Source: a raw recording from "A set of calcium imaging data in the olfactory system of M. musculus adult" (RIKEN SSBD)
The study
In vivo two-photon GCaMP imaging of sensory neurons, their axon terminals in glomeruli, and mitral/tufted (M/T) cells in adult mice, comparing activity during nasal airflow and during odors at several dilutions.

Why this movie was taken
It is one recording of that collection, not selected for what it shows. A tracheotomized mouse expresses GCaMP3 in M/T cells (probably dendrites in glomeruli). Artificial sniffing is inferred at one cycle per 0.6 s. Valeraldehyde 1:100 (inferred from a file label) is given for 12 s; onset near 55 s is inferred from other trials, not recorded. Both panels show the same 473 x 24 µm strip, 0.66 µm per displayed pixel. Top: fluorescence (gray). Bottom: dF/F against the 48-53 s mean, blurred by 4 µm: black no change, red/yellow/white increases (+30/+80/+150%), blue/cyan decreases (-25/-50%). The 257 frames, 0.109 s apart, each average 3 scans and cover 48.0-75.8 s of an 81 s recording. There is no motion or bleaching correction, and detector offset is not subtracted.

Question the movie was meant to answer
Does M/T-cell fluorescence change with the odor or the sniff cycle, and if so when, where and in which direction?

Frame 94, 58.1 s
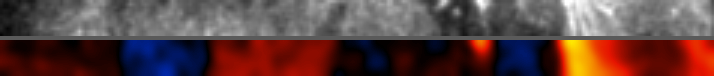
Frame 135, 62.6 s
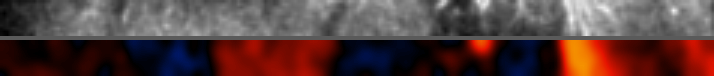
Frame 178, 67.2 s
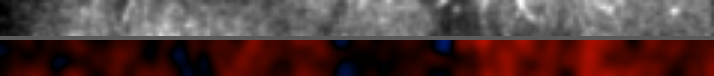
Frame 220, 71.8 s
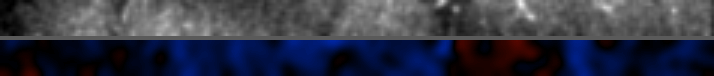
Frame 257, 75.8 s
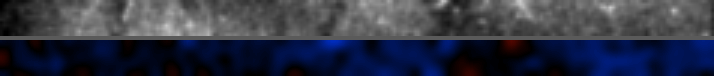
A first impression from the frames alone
Suppressed glomeruli overshoot at odor offset, and each rebound lasts a different time. Seen: both stretches stay below baseline until about 67.0 s, then cross it and rise to about 17-22% (68.6 and 69.4 s). The longer stretch loses its excess by about 71 s. The other is still raised at 73.4 and 74.9 s. The rebound is much larger than the 5-8% suppression before it, so it is not a simple return. Earlier notes report it in all four trials. Inference: it may be post-inhibitory rebound, release of rested airflow-driven terminals, or a true OFF response. The different durations suggest glomerulus-specific mechanisms instead of one global gain change.

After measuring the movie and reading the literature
Silenced smell units overshoot when the odor ends
In a mouse's olfactory bulb, two small patches that an odor had dimmed became brighter than before the odor once it stopped, in all four repeats of one odor in one field, and one patch stayed bright longer than the other and followed the nasal airflow more strongly than before.

What could not be tested comes first. There is no blank, no other odor, no terminal imaging, no varied odor duration and no stimulus log, so cause and seat are untested, and every count is from one field and one odor.

Two stretches of inferred mitral/tufted neuropil that valeraldehyde suppresses become brighter than before the odor when it ends, in 4 of 4 trials. Stretch A, beside the 80 µm excited glomerulus, lies about 5-9% below baseline during odor and averages 7-12% above it at 68-70.5 s. Stretch B, before the bright processes, goes from about -5% to +8-13%. No 2.5 s average before the odor exceeds 2.2%. The rise coincides with the fall of the excited processes, to within about 0.25 s.

The durations differ, less cleanly than first written. B keeps 42-75% of its rebound in the last five seconds and A none to 37%, 4 of 4 trials. By half-decay the order holds in only 2 of 4, and A ends near 71 s in 2 of 4. The quoted 17-22% are single-frame peaks.

The odor cuts the sniff-locked signal to 28-42% in A and 39-51% in B, so suppression includes loss of ongoing airflow-linked activity. Afterwards B exceeds its pre-odor maximum in 12 of 12 windows, against 0 of 12 in A and in C. Divided by local brightness, B's excess is 42, 42, 21 and 8%, shrinking over trials.

Could processing have produced this? Three-scan averaging and 4 µm blur act equally in all epochs. The excerpt hides when B's rebound ends. Unsubtracted offset shrinks percentages but cannot reverse their sign. Without motion correction, fine structure changes in trial 18 during odor and trial 16 after it; trial 17 is stable after offset and shows both rebounds. Axial motion was not measured directly.

Post-inhibitory rebound is the best explanation, by inference. Against it: a third, weakly suppressed stretch does not rebound, and deeper suppression of A goes with smaller rebound across trials, though the baseline also rises. Released sensory terminals and a separate OFF response remain open. Rebound larger than suppression does not exclude simple release, since the indicator may floor. Different durations do not establish different mechanisms.

The nearest paper opened, PMC3578271, reports inhibited juxtaglomerular neurons rebounding above baseline in 4 of 7 cells, with variable size. Mitral OFF responses are also known (PMC4219419). The probable source paper could not be read. What is left as new is narrow: M/T neuropil rebound whose residual differs between two neighbours, with raised airflow locking in one.

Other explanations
1. Release or rest of sensory terminals, or end of odor antagonism at receptors, about 22%. For: B's sniff-locked signal exceeds pre-odor in 12 of 12 windows. Against: A's does not (4 of 12) and C's never does (0 of 12), though C was reduced only about 20%. Not separable without terminal imaging.

2. Separate OFF response not caused by the inhibition, about 10%. For: 1 of 3 suppressed stretches does not rebound; B's rebound is wider than its visible suppression. Against: the rebounding stretches contain the strongly suppressed ones. Needs varied odor duration.

3. Artefact (axial shift, blood absorption, bleed, drift), about 7%. For: fine structure shifts around odor or offset in trials 16 and 18, and axial motion was not measured directly. Against: trial 17 is stable after offset (0.95-0.98) with full rebounds; C changes structure as much as A in trial 16 without brightening; neighbours fall or stay flat; rebound follows region borders.

4. Spontaneous upswing, about 1%. A and B co-fluctuate before odor (r 0.38-0.57), but 2.5 s means never exceed 2.2%, against 7-13% after offset in 4 of 4.

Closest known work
NEAREST, PMC3578271 (opened): mouse juxtaglomerular neurons in vivo. Inhibited neurons resumed firing after the odor and 4 of 7 rebounded above the pre-stimulus rate, with variable size. OFF responses in 3% of responding cells and 2% of responding glomerular regions. Same: inhibition, then rebound of variable size. Different: juxtaglomerular cells, organic dyes and spikes, 2 s pulses. LEFT AS NEW: rebound in inferred M/T glomerular neuropil, residual duration that differs between two neighbours, and a sniff-locked signal raised after odor in one of them.

PMC4219419 (opened): mitral cells occasionally show off-responses; none in almost 1000 external tufted cell-odor pairs. Different: single somata, not tied to suppression in the passages read.

PMC8127944 (opened): adds 1 s to the response window because inhibition can induce rebound excitation in tufted cells (cites Cavarretta 2018). Not measured in the passages read.

PMC11908152 (opened): suppressed M/T glomeruli by calcium imaging; post-odor rebound not mentioned in the passages read.

PMC6597857 (opened): artificial inhalation and M/T suppression; no rebound in the passages returned.

PMC7335155 (opened): sensory neuron antagonism with OMP-GCaMP3, valeraldehyde in its panel; no rebound in the passages read.

PMC13116878 (opened): airflow-dependent basal glomerular activity; no rebound in the passages read.

PMC5719977: search words not matched. PMC4863144: nothing relevant in the passages read.

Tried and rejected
- A first script failed on a missing library.
- Choosing the best frequency per window favours short windows; replaced by a fixed 1.668 Hz fit in equal windows.
- Time to half of peak was tried as a duration measure: it separates A and B in only 2 of 4 trials. The residual at 71-75.8 s separates them in 4 of 4. Both are reported.
- 'Deeper suppression gives larger rebound' comes out reversed across trials for A, with a rising pre-odor level; not claimed in either direction.
- Lateral motion and bleed from bright processes do not explain the result; small structural changes around odor or offset in trials 16 and 18 remain.
- Wider ROIs and ROI halves give the same pattern.
- '71 s' as a general end of the A rebound: rejected, 2 of 4.

